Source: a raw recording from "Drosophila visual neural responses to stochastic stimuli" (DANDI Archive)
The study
The authors image motion-detection neurons in the optic lobe of living Drosophila by two-photon microscopy while the flies view visual stimuli. They alter ion channel expression in single upstream cell types to ask how input timing sets the speed tuning of direction-selective T4 (light edges) and T5 (dark edges) cells.

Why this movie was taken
This female fly is, by its label (T4T5_GC6f_Mi1), a genetic control: Mi1 driver, no manipulation. Mi1 is an excitatory input to T4. T4 and T5 express GCaMP6f (brighter as calcium rises; 930 nm excitation). Left panel: fluorescence, fixed contrast. Right panel: dF/F against each pixel's 25th percentile in this clip, black -54.7% to white +694.9%, dim pixels damped. Clip 0-59.69 s, 195 frames, each averaging 4 raw frames (1-780 of 11199) at a stated 13 Hz (a series header says 3 Hz, taken as an error); 1 px smoothing. Frames appear already motion-corrected, which can leave black margins and jumps; no bleaching correction. Stripes or uniform flicker are probably stray stimulus light. Stimulus content and times, scale and orientation are not recorded.

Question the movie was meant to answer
Does T4/T5 calcium signal change during this clip in a control fly, and if so where and when?

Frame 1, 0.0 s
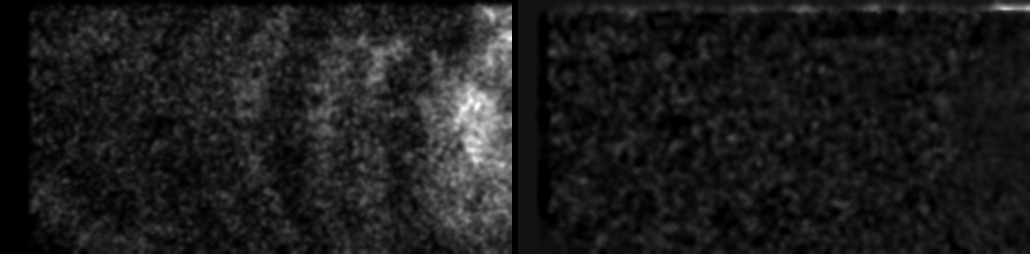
T4 and T5 are the fly's first direction-selective neurons, and GCaMP6f reports calcium in both. In earlier anatomical work, T4 dendrites in the medulla collect light-edge signals from Mi1 and other columnar inputs, while T5 dendrites in the lobula collect dark-edge signals from Tm cells. Each cell compares inputs from neighbouring points in space that arrive with different delays, so it depolarises most to motion in one direction. Its axon then ends in one of four lobula plate layers, sorted by preferred direction. Changing ion channels in an input such as Mi1 could shift those delays and so the speed tuning. This fly carries the Mi1 driver without a manipulation and should show the normal circuit.

At the start, the population appears to be near resting calcium. The densest or most strongly labelled neurite mass shines at one side of the field, and fainter bands beside it are probably layered T4/T5 arbors, though the neuropil cannot be named without orientation. That brightness alone does not mean activity: dF/F is low there and only grainy elsewhere, including the close-up, as expected from photon noise. The bright strip along the border is probably a motion-correction edge, not a calcium response.

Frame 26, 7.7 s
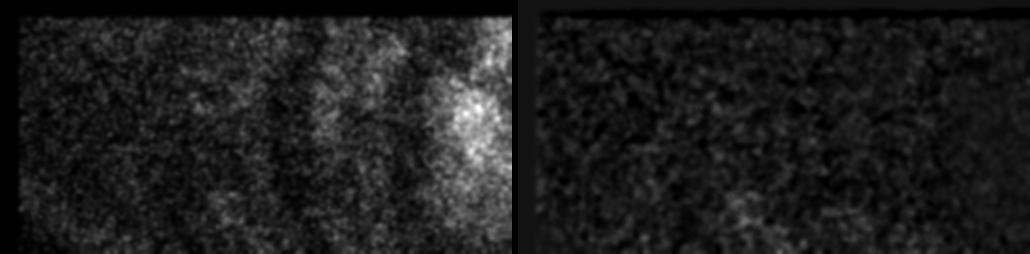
By 7.7 s a small group of T4/T5 neurites may be starting to respond, after an earlier weak response elsewhere in the arbors. From 0.3 to 2.2 s the band beside the brightest mass was raised at its end nearest the border strip, by about 60% at 1.2 and 2.2 s, with a milder rise in the more distant band and a brief one along a fine oblique process. All had faded by 2.8 s. Alignment was still settling at first, but the 2.2 s peak came after it steadied and the brightest mass did not brighten with it, so this was probably a real calcium transient, perhaps the tail of a response that began before the clip.

The population then rested until 7.7 s, when a patch near the edge of the field opposite the strip rose in fluorescence and dF/F, broader and more coherent than photon noise. A local rise fits retinotopic wiring, in which each cell views a small part of visual space, so a local moving edge would probably drive only a few neighbours. One time point cannot show whether it lasts. The brightest mass keeps low dF/F, so its brightness reflects label density or resting indicator.

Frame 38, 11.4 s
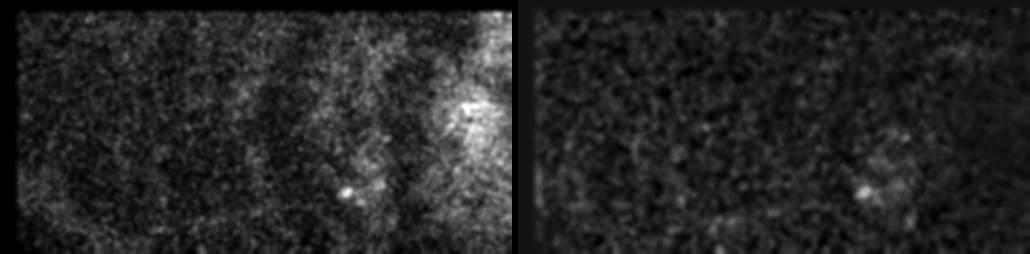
A small cluster of T4/T5 neurites now shows a sharp calcium rise, the clearest local response so far. The arbor region beside the brightest mass was near baseline at 10.8 s; a compact spot lights up at 11.1 s and by 11.4 s is intense, with a weaker patch around it, all raised in fluorescence and dF/F. The spot is probably one strongly active terminal or neurite, and the patch its less-driven neighbours. It lies toward the end of the band opposite the border strip. Such a rise within about 0.6 s fits GCaMP6f following a burst of depolarisation.

The response is probably visual. Since about 8 s a uniform offset has climbed equally over labelled bands and dark gaps, as stray light would if the screen were filling with light, and another control fly of this genotype brightens at nearly the same time in its recording. A light edge crossing small receptive fields, and so T4, is the simplest guess, though the stimulus was not recorded. The patch at 7.7 s had largely faded by 8.3 s, and the parallel band was weakly raised, by about a quarter to a third, at 8.6-9.5 s, when a slight tissue shift could have contributed. The brightest mass stays low in dF/F.

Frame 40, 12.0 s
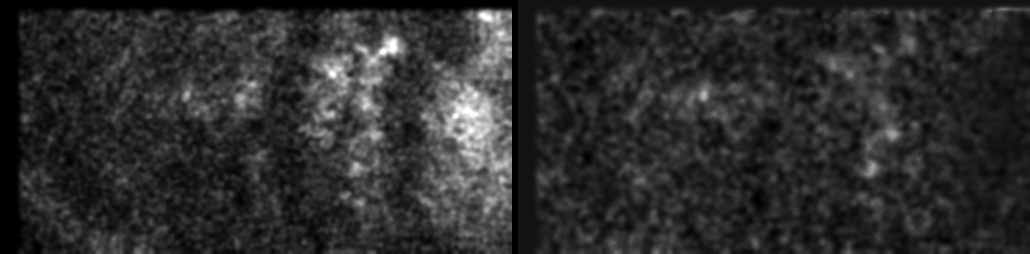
A wave of calcium entry now runs along the T4/T5 arbors, recruiting neighbouring groups of neurites in turn. By 11.7 s the response had spread from the first spot into a chain of active clumps along the band beside the brightest mass. By 12.0 s the first spot has largely faded, while the far end of that band, the adjacent parallel band and a patch in a more distant band have brightened.

Neighbouring arbors view neighbouring points in space, so this order is what a moving edge crossing successive receptive fields would produce. The near-simultaneous rise in separate bands could reflect different layers or neuropils sharing that map, though which they are is unknown. Spontaneous activity seems less likely for such an ordered spread, but stimulus times are missing. A small alignment shift has returned the border strip; it cannot easily explain the sequence, since the brightest mass keeps low dF/F.

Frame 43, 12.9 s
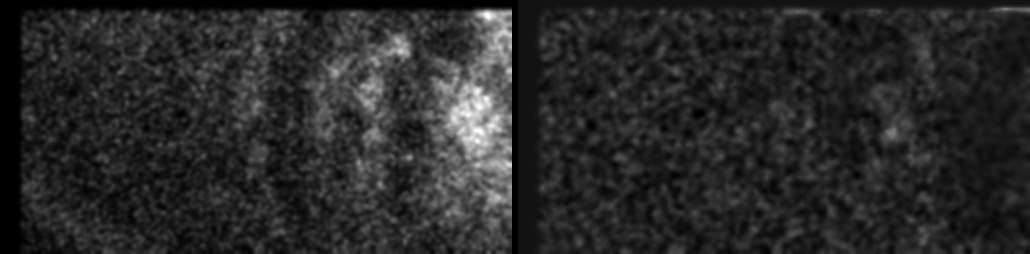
The T4/T5 response peaks and then collapses, as a brief volley would once its drive ends. At 12.3 s the middle of the band beside the brightest mass becomes the most active site, with connected bright segments reaching toward its neighbour, where a second patch is also active. These could be branches of one strongly driven cell or touching arbors of several. By 12.6 s both have weakened, and by 12.9 s only a faint mid-band residue remains in dF/F. The more distant band has also fallen quiet. This decline over about 0.6 s fits calcium clearance and GCaMP6f unbinding after input stops.

The order complicates a simple one-way wave, because the strip-end spot faded while activity strengthened back in mid-band. The volley nevertheless began at the end opposite the border strip, so its overall travel is still toward the strip, with mid-band cells probably responding more strongly or for longer. A moving edge remains the simplest account; several local stimulus changes could mimic it. Slight tissue movement may alter the apparent shapes, yet the brightest mass again keeps low dF/F, so a calcium transient remains the likelier explanation.

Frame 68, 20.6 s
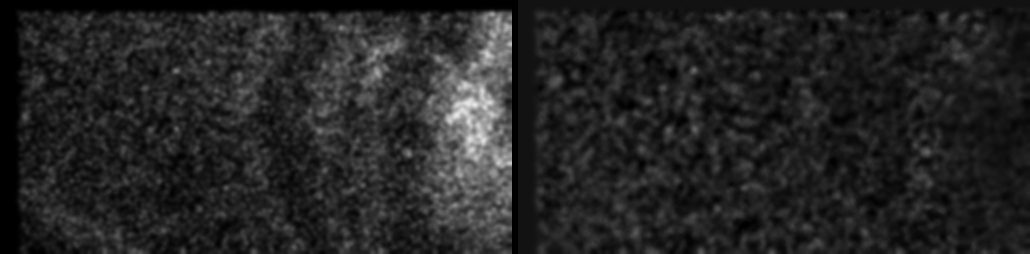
The T4/T5 population has returned to resting calcium and shows no new response in its bands through 20.6 s. The mid-band residue has sunk into noise by about 13.8 s, so the active neurites cleared their calcium within about a second of the last faint signal, and the volley left no lasting elevation. The arbor bands stay faintly visible from resting indicator, without compact bright clumps.

The uniform offset that climbed before the volley stays high and steady from about 13 to 20.6 s. It is the same over labelled bands and dark gaps, so it is probably stray light from a lit screen and not a calcium rise. Silence under a lit but unchanging scene is what direction-selective cells should show, since they need input that changes from one point in space to the next; motion in a direction or place these cells ignore would look alike. At 20.6 s a faint grainy rim flanks the brightest mass in dF/F, but it is barely above noise and could reflect slight tissue movement along that steep brightness edge, so I do not count it as a response.

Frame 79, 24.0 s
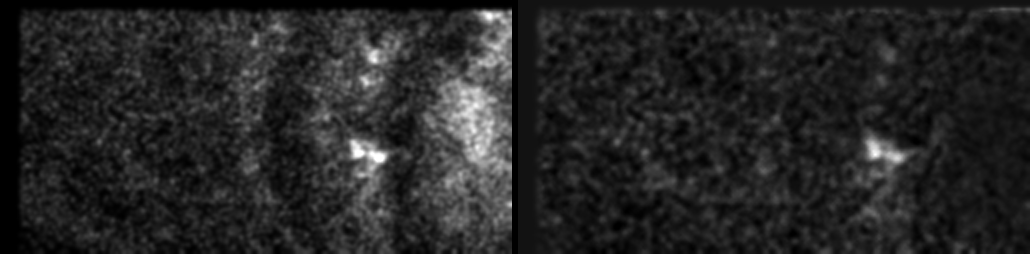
A second volley of calcium entry begins in the T4/T5 arbors, about 12 s after the first. The band beside the brightest mass lifts weakly at 23.4 s in its stretch away from the border strip; at 23.7 s a two-lobed spot lights up there, and by 24.0 s it is intense, with a weaker patch next to it and two fainter spots further along the same band toward the strip. All are raised in fluorescence and dF/F, while the brightest mass stays low in dF/F, so tissue movement is an unlikely cause.

The two lobes are probably neighbouring terminals or branches, of one cell or two. The separated spots more likely belong to different cells viewing different points in space, with the strongest group receiving the best-timed or strongest input. Activity returning to the same band shows that these neurites can be recruited again. The uniform stray-light offset has been falling since about 21 s, so the screen is probably darkening and a dark edge, driving T5, is plausible. Another control fly responds at the same moment in its recording, which makes a spontaneous burst unlikely.

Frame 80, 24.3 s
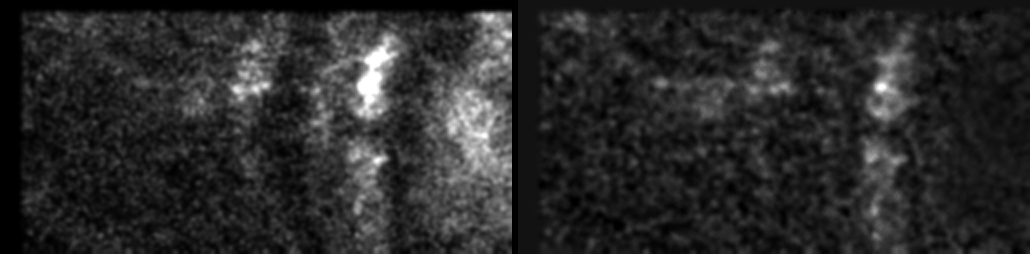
Calcium activity shifts along the T4/T5 arbors within about 0.3 s, as some neurites clear their calcium and others are recruited. In the band beside the brightest mass, the two-lobed group that led at 24.0 s has mostly faded. The two weak spots further along have grown into a connected chain of intense clumps, with a milder rise along the rest of the band. The parallel band brightens slightly, and a more distant band gains a patch roughly level with the chain, with a fainter streak beyond it. All but the slight parallel-band rise are clear in dF/F, and the brightest mass stays low, so tissue movement is unlikely.

This handover resembles the first volley, strengthening the case for a repeated stimulus, such as an edge crossing successive receptive fields. The level patches probably belong to the same retinotopic columns, perhaps as different compartments of the same cells. Two time points cannot separate smooth motion from several local inputs, and the early weak spots show that recruitment was not strictly sequential.

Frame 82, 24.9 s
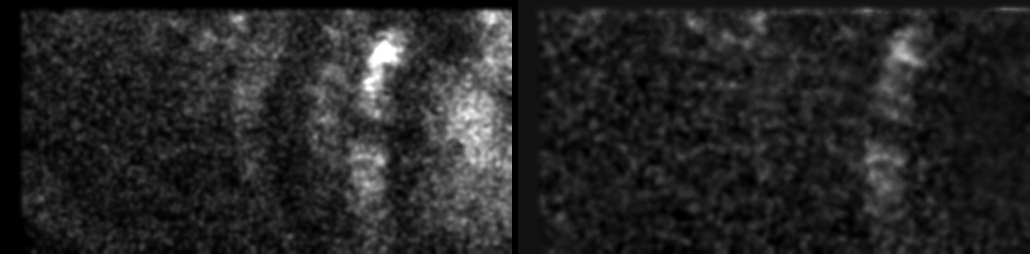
Calcium activity keeps advancing along the T4/T5 arbors in one direction while the neurites behind it clear. In the band beside the brightest mass, the chain's strongest site at 24.3 s was its middle. By 24.6 s the rise had strengthened toward the end away from the group that led at 24.0 s, and by 24.9 s that end leads while the middle fades. The patch in the more distant band fades over the same interval, and by 24.9 s weak spots appear further along in the same direction. Those spots lie near the motion-correction edge, so they are less certain.

This ordered shift strengthens the case for an edge crossing successive receptive fields, with separate bands probably sharing the retinotopic map, although several timed local inputs could mimic it. The band's earlier-active stretch stays raised, perhaps from slow calcium clearance or continuing weak drive. The parallel band is also raised, diffusely and by roughly half at 24.3-24.6 s and a third at 24.9 s, so its slight brightening was real. Its cells are driven far less than those of the leading band, which nearly triples its mean signal, as expected if the two bands prefer different motion.

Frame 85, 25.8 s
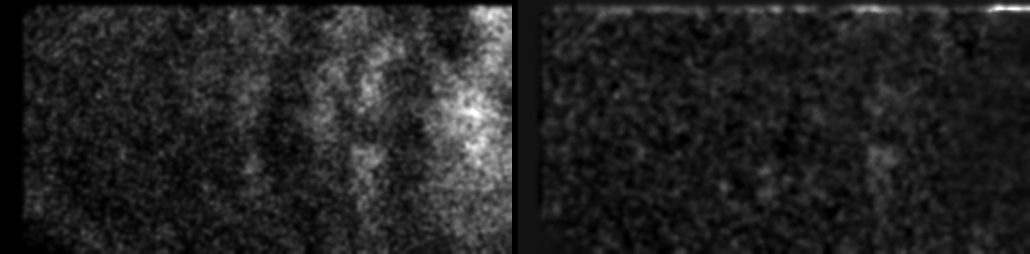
The second T4/T5 volley ends much as the first did, with calcium falling back toward rest about 1.5 s after onset. The end of the band that led at 24.9 s loses most of its signal by 25.2 s and is near baseline in dF/F by 25.8 s, as expected if depolarisation stops and the cells clear calcium. In the more distant band, one of the doubtful spots near the field edge sharpens in fluorescence and dF/F at 25.2 s, then fades, so it was probably a brief late response.

The band's earlier-active stretch declines more slowly and keeps a faint rise at 25.8 s. Because the later, stronger site cleared first, slow clearance alone is a weaker explanation; continuing weak input or a different neurite compartment is plausible. The two volleys' similar durations and decays favour a repeated stimulus, though without proving it. The brightest mass keeps low dF/F, while the returning border strip reflects alignment.

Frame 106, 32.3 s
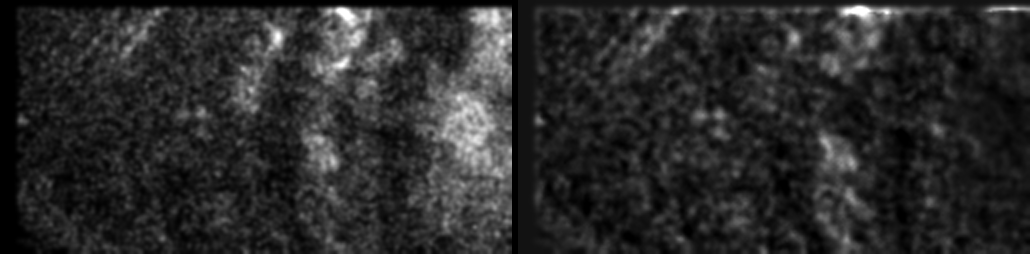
A third volley of calcium entry recruits a different set of T4/T5 arbors. The last trace of the second volley had gone by about 27.5 s and the population rested until 31.4 s. At 31.7 s the parallel band, only weakly active last time, rises in its stretch away from the border strip, and by 32.3 s a second stretch close to the strip is as strong. A more distant band brightens, small spots appear beyond it, and fine oblique processes light up farthest from the brightest mass. Away from the strip, the band that led the second volley shows little dF/F rise.

If these bands are lobula plate layers, the switch could mean motion in a new direction, since each layer has its own preferred direction; a different edge polarity or position is also possible. The oblique processes are probably T4/T5 fibres or dendrites. The tissue shifted slightly, which may exaggerate patches at the field edge, but not easily the separate interior rises. The stray-light offset had fallen to its low level by about 27.5 s and climbs again from about 31.4 s, some 24 s after its previous rise began, so a repeating light cycle is likely even though the volleys themselves are unevenly spaced at about 12 and 8 s.

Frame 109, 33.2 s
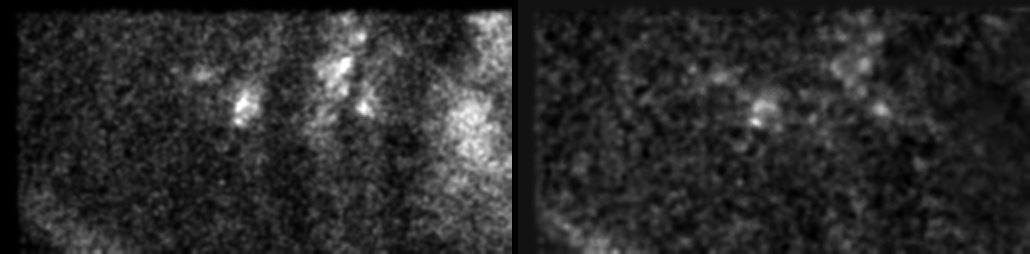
The third T4/T5 volley continues, and calcium activity moves along several arbor bands together while other neurites clear. In the more distant band, a diffuse rise along its length at 32.6 s weights toward the inner end by 32.9 s and condenses there into an intense spot by 33.2 s. The band beside the brightest mass also shifts inward, from a patch near the field edge to a compact spot roughly level with the other. The parallel band's strong stretch persists inward of the edge, but its second stretch and the oblique processes fade.

Matched shifts fit an edge crossing a retinotopic map shared by the bands, probably travelling opposite to the second volley, although timed local inputs could mimic it. The brightest mass barely moves and stays low in dF/F, so tissue shift is unlikely; the rise in a far corner could be a margin effect. Recruitment of the previously quiet band weakens my suggestion of a simple switch between layers.

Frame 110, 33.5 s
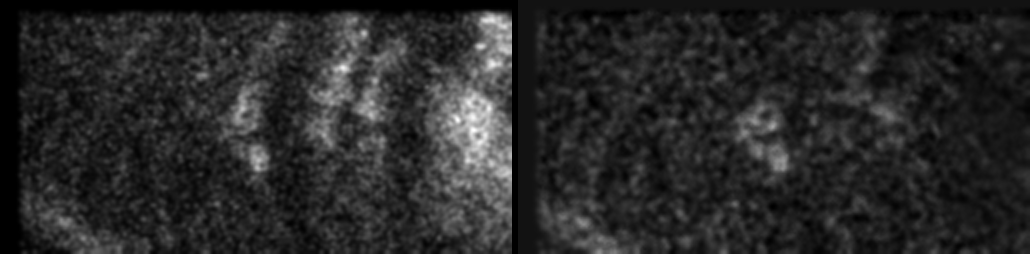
The third T4/T5 volley is now winding down in most arbors, while its leading edge advances in the more distant band. The intense spot there at 33.2 s has dimmed to a weaker, patchy residue, and a new compact spot has appeared further inward along the same band, raised in fluorescence and dF/F. The first neurites are probably clearing calcium as neighbours are recruited, continuing the inward shift as expected if an edge were still crossing successive receptive fields.

The other bands do not keep pace. The parallel band's strong stretch falls sharply, and the spot beside the brightest mass dims to a faint streak without a clear new partner level with the distant one. This weakens my view that the bands move together; their cells may differ in tuning, or their inputs in timing. The bands' outlines remain visible with little dF/F, so they mostly show resting indicator. A slight tissue shift may alter their shapes but cannot easily produce the new isolated spot.

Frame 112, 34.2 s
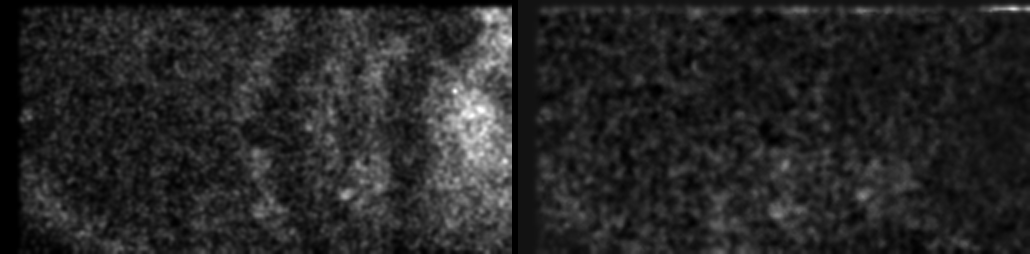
The third T4/T5 volley keeps travelling inward along the arbor bands while its amplitude drops toward rest. In the more distant band, the first neurites clear by 33.8 s and the newer spot persists. By 34.2 s that spot has faded to a weak trace, and a fainter rise appears further inward. The band beside the brightest mass also gains a small spot by 33.8 s, roughly level with the distant one, and its activity lies further inward by 34.2 s.

This corrects my last note: the near band does keep pace, only more weakly. Shared progress favours an edge still crossing a retinotopic map common to both bands, with weaker peaks perhaps reflecting poorer input or fewer labelled neurites there, though locally timed inputs remain possible. The parallel band shows little dF/F rise. The brightest mass holds its place and low dF/F, so tissue movement cannot easily explain the advance; the returning border strip is alignment.

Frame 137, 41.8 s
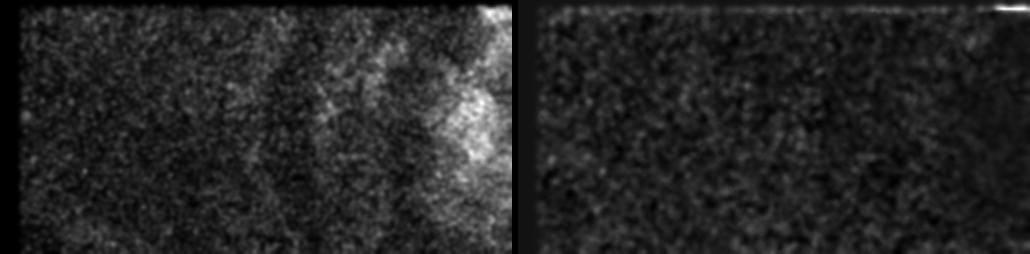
The third T4/T5 volley ends with its strongest local response, as the sweep reaches the stretch opposite the border strip. At 34.5 s a compact spot at the margin of the band beside the brightest mass rises to about 400% dF/F, with branching neurites around it, while the more distant band lights level with it and fine curved processes beyond brighten. The spot roughly halves by 35.1 s, as activity passes to the band's last visible stretch. That stretch stays raised through 36.0 s and reaches baseline by about 37 s. Calcium has therefore travelled the visible length of the band in about 3.5 s, in order, which favours an edge crossing the retinotopic map.

This spot also began the first volley at 11.1 s, when activity ran the other way. Leading one sweep and coming late in the other fits an edge reversing direction over fixed receptive fields. Overlapping terminals of oppositely tuned cells, or one cell with incomplete direction selectivity, could explain why the site answers both.

From about 37 to 41.8 s the bands rest, although the stray-light offset stays high, so a lit screen alone does not drive these cells.

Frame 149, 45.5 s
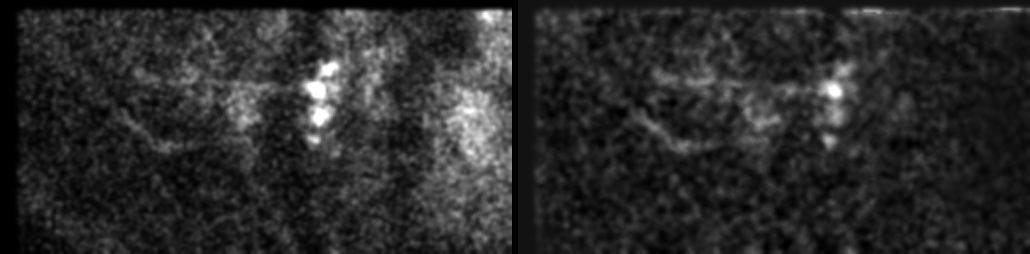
A fourth volley of calcium entry starts in the T4/T5 arbors, and it shows up along fine fibres as well as in terminal-like clumps. The population stayed at rest through 44.3 s. At 44.9 s a patch brightened near the border strip, too near the margin to count firmly as the onset; at 45.2 s a first intense clump appeared in the parallel band. By 45.5 s a chain of intense clumps fills that band, with a weaker patch in the next band out. A thin process runs from the chain across that band and beyond, and an oblique process lights up nearby.

The clumps are probably axonal swellings or terminals, and the thin process an axon or neurite of the same cells, so calcium rises in several compartments at once. This supports matched patches sometimes being parts of one cell. The brightest mass stays low in dF/F, against tissue movement.

Onset gaps of roughly 12, 8 and 13.5 s are uneven, but a stimulus repeating about every 24 s with its direction reversed could produce them, because a reversed edge reaches the same receptive fields after a different delay. Two other control flies also respond at about 45 s in their recordings, so the timing is probably set by the stimulus.

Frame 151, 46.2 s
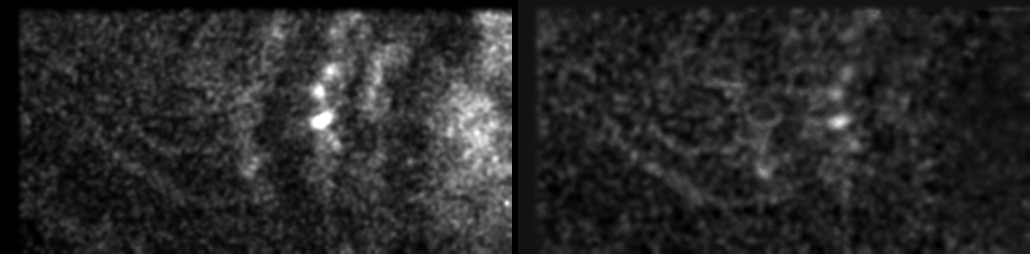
The fourth T4/T5 volley sweeps inward, and calcium rises along whole processes as well as in the bands. In the parallel band, the strongest response passes from the clump leading at 45.5 s to its inward neighbour by 45.8 s, which still leads, though weaker, at 46.2 s.

The oblique process peaks at 45.8 s and can be traced into the more distant band, with a fainter trace on toward the parallel band, as expected if one axon supplies the terminals near its far end. Overlapping cells could look the same. By 46.2 s it has faded, while a roughly parallel fibre further inward and a spot at the distant band's inward end are faintly raised. This order fits an edge recruiting successive columns, axons included, in the third volley's direction.

In the distant band, the active neurites briefly outline a dark, rounded profile, perhaps an unlabelled process of a postsynaptic tangential cell. Slight tissue shift alters shapes, but the brightest mass keeps low dF/F.

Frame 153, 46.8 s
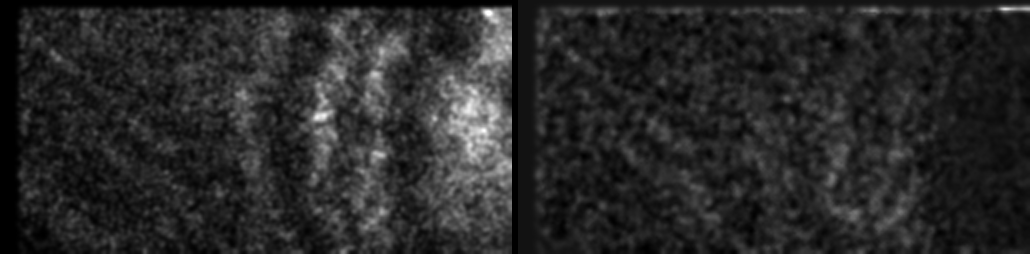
The fourth T4/T5 volley loses amplitude while its front keeps moving inward, so the cells that fired first clear calcium as neighbours are weakly recruited. In the parallel band, the clump that led at 46.2 s falls by 46.5 s, when a diffuse rise and two small spots appear further inward. By 46.8 s the clump still stands out in fluorescence because its calcium has not fully cleared: its dF/F drops from about 520% at 45.8 s to 220% at 46.5 s and 125% at 46.8 s, halving roughly every 0.4 s, a plausible pace for clearance and GCaMP6f unbinding after input stops. Only a dim streak and faint traces further inward remain.

The band beside the brightest mass gains a weak inward rise at 46.8 s, and faint curved traces seem to link the two bands. These could be processes crossing between them, but they barely exceed noise, and a small tissue shift could contribute.

The inward oblique fibre stays raised at 46.5 s and then fades, so axonal calcium is also clearing. This resembles the third volley's ending, favouring a similar stimulus, probably an edge leaving the best-driven columns.

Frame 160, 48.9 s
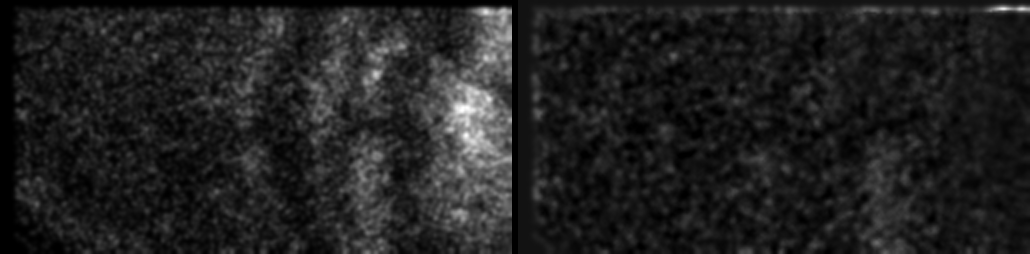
The fourth T4/T5 volley leaves the parallel and more distant bands but persists in the band beside the brightest mass, in its stretch away from the border strip. At 47.1 s a thin curved process links the parallel band to that stretch, clearer than the faint traces at 46.8 s, so real neurites crossing between bands now seem more likely. The curve breaks into spots by 47.4 s and then clears, while the band's end keeps a compact bright spot.

By 48.0 s neurites along about half of this band are raised; they dim at 48.3 s, recover at 48.6 s and weaken by 48.9 s. Renewed input or small focus shifts could cause the fluctuation. Activity reached this stretch last, as in the third volley, so its lateness probably reflects an edge arriving there last and needs no separate late response. Its persistence is different: this stretch also outlasted its neighbours in the second volley. In both, the stray-light offset was falling, here from about 47 s, so a dark edge may drive these cells, perhaps T5, for longer.

The parallel band's clump no longer stands out, as expected once its calcium has cleared.

